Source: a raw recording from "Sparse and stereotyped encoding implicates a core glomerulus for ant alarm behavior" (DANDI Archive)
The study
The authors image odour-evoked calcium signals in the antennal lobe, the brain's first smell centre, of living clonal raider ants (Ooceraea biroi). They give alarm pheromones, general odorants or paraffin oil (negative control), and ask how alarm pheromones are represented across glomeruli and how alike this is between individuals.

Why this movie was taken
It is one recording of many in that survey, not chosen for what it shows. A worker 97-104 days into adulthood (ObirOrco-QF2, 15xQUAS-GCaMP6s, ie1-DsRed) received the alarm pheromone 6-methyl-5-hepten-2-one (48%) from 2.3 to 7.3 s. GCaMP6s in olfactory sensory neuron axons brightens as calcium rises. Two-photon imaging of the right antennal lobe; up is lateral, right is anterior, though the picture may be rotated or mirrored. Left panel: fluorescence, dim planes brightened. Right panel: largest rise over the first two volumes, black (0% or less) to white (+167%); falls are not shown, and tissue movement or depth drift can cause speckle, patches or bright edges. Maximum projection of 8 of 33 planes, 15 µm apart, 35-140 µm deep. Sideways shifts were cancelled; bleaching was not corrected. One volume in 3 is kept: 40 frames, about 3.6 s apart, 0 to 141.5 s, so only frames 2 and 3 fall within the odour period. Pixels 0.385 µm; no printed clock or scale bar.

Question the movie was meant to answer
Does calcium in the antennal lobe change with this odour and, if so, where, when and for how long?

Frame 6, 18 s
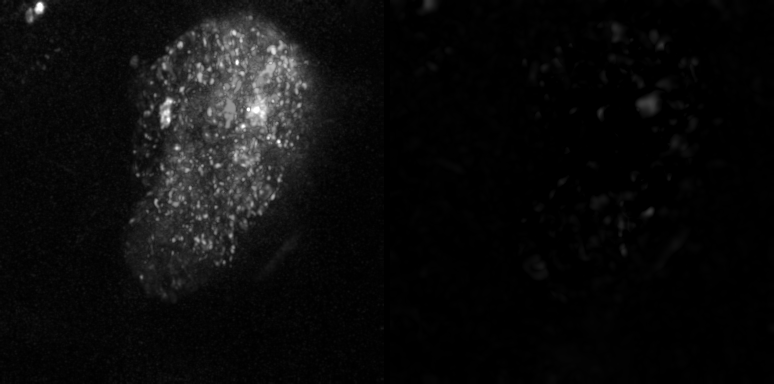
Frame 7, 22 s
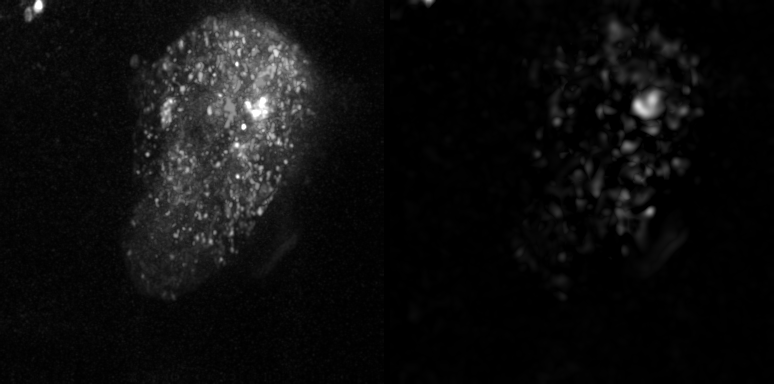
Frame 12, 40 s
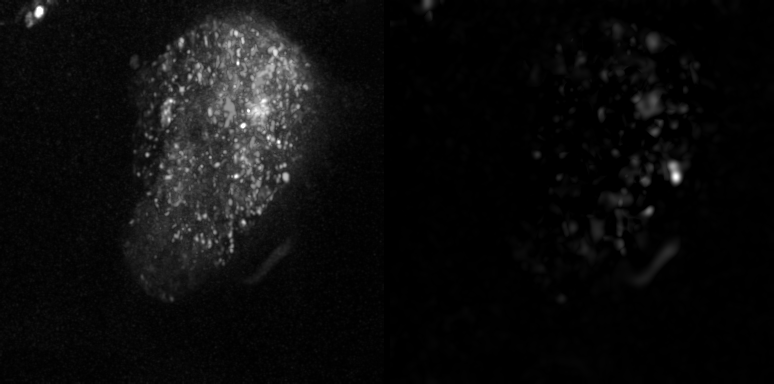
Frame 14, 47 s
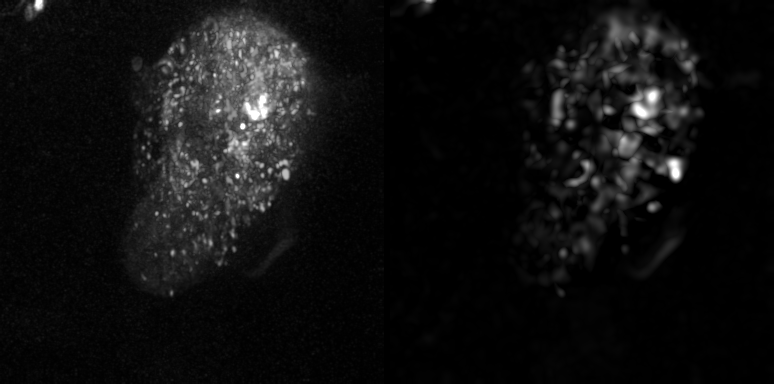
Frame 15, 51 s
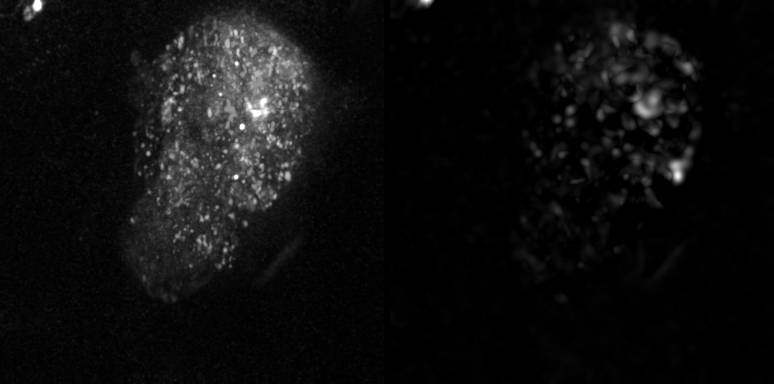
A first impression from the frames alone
One odour-timed site stays raised long after a 5 s pulse and falls to the lobe-wide level only by about 109 s. Seen: a compact rise emerges by 7 s and stands alone at 15-18 s when the rest of the map is nearly empty. It is conspicuous to about 58 s and indistinct from its neighbours by 109 s. The notes measured about five to six times the lobe-wide level early and two to three times at 62-105 s. Known: GCaMP6s decay alone takes seconds. Inference: if this is calcium, the receptor neurons or their terminals stay active for tens of seconds, through lingering pheromone, slow receptor-Orco deactivation, afterdischarge or slow calcium extrusion. Such a lasting input could outlive the odour and help sustain an alarm state. Depth displacement beside bright tissue remains the main rival.

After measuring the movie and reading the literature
Ant smell-centre spot outlasts a brief odour
In one ant, one spot in the brain's smell centre brightened in 2 of 2 recordings with a 5-second alarm odour and was still bright some 40 seconds later, did not do so in the 1 recording with a different odour, and in the single long recording faded over roughly another minute.

Four tests that the claim needs cannot be run with these files: alignment in depth, a calcium-insensitive channel, paraffin oil in the same ant, and odour clearance. No second recording goes beyond 47 s. The claim is therefore about one spot in one ant.

That spot brightened after 6-methyl-5-hepten-2-one in 2 of 2 trials. In the long movie, judged only where the rest of the lobe was quiet, it rose 36% at 11-18 s, 53% at 25-29 s, 49% at 40-44 s, 29% at 62-76 s and 8% after 105 s. It ranked above all 447 other discs in 7 of 7 frames from 11 to 33 s. After 40 s some discs exceed it, so the tail would not be noticed alone. Its decay constant is 33 to 78 s depending on model, and the raw panel does not constrain it.

In the second trial the raw site-to-surround ratio rose from 1.75 to 2.60 and was 2.91 at 38-48 s. In the 1 trial with 4-methyl-3-heptanol the spot averaged 1-9% in the rise map while another glomerulus reached 92% and decayed faster, in about 12-18 s by most fits. This makes movement alone, or slow indicator alone, unlikely.

Several measurements go the other way. The spot overlaps tissue bright at rest, and in quiet frames its absolute raw brightness does not exceed frame 1; it rises only relative to a fading lobe. Its value follows lobe-wide speckle (r 0.53). In the other-odour movie its raw ratio rose early from 1.63 to 1.99 before settling, so a small response there is possible. Registration between movies is moderate, r 0.61-0.64. The large rise in the second trial began around 10 s with a lobe-wide jump. Other rest-bright patches fade over the long movie, so part of the late decline may be general. A maximum projection of 8 planes, with only rises shown and depth uncorrected, could have produced part of the signal and sets its size. The reader's end point at 109 s coincides with a depth change.

The cause is untested. Odour lingering after a 48% pulse is my leading guess; slow receptor shut-off is possible; a role in sustaining alarm is speculation. The nearest paper opened, PMC11265976, describes slower decay to 3-hexanone in one glomerulus of old ants; what is left as new is this odour and the longer time course, in one ant. The source paper could not be opened and may already show it.

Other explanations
1. Depth displacement, with a maximum projection over 8 sparse planes and rise-only display. It could produce a local rise next to bright tissue, and it certainly changes the amplitude. For: site follows speckle (r 0.53); raw brightness not above frame 1; 15 um plane gaps. Against: two other rest-bright patches average 3-4% at 10-20 s where the site is at 36%, the site follows odour identity in the 3 trials of this ant, and it returns to 8% after 105 s. As the sole cause about 15%; as a contributor, near certain.
2. Lingering odour in tubing, air or sensillum driving an ordinary response. For: 48% source; main-movie peak among quiet frames at 25-29 s and replicate still high at 47 s. Against: another 48% odour decays faster, though volatility and receptor differ. About 50%; untested.
3. Slow receptor-Orco deactivation, afterdischarge or slow calcium extrusion. About 25%; untested.
4. Indicator kinetics. Faster decay elsewhere in the same ant; under 5%.
5. Spontaneous or drifting resting calcium. For: the rest-bright patches fade through the movie (ratio 3.42 to 1.87, and 2.14 to 1.48), so part of the site's raw decline may be general fading. Against: rise in 2 of 2 trials after this odour. About 5%.

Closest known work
Nearest opened: PMC11265976, same group and ant line, receptor-axon calcium; reports that 3-hexanone responses in PGb decline more slowly in old ants. Left as new: a different odour, 6-methyl-5-hepten-2-one, and a time course followed to 142 s, in one ant. PMC5960692 (opened): Drosophila receptor axons with a median 27% prolonged responses to 10 s odours with measured near-rectangular pulses; most positive responses in most glomeruli returned to baseline within the 20 s recording. Left as new: longer duration, but without measured odour clearance. PMC2841603 (opened): Camponotus fellah projection neurons, some prolonged tonic responses, over seconds. PMC3499765 (opened): receptor type affects response dynamics in flies; no minute-long response in passages read. PMC9941220 (opened): alarm pheromone identification, no neural time course in the passage read. PMC10334690 (source paper): not openable.

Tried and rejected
Early-late frame pairing by texture: correlations only 0.41-0.81; the early site was brighter in 29 of 29 listed pairs, but late partners repeat and bleaching biases this, so it is weak. Decay fit in the replicate: tau at its bound, no decay resolved. Raw-ratio decay fit: unconstrained. Single decay time of 53 s: replaced by a 33-78 s range. 109 s as offset: rejected, coincides with depth change. Matching glomeruli across ants: not reliable. Saturation: at most 6% of site pixels here, 35% in the replicate, so its peak is a lower bound. One further literature search failed because searches had run out.

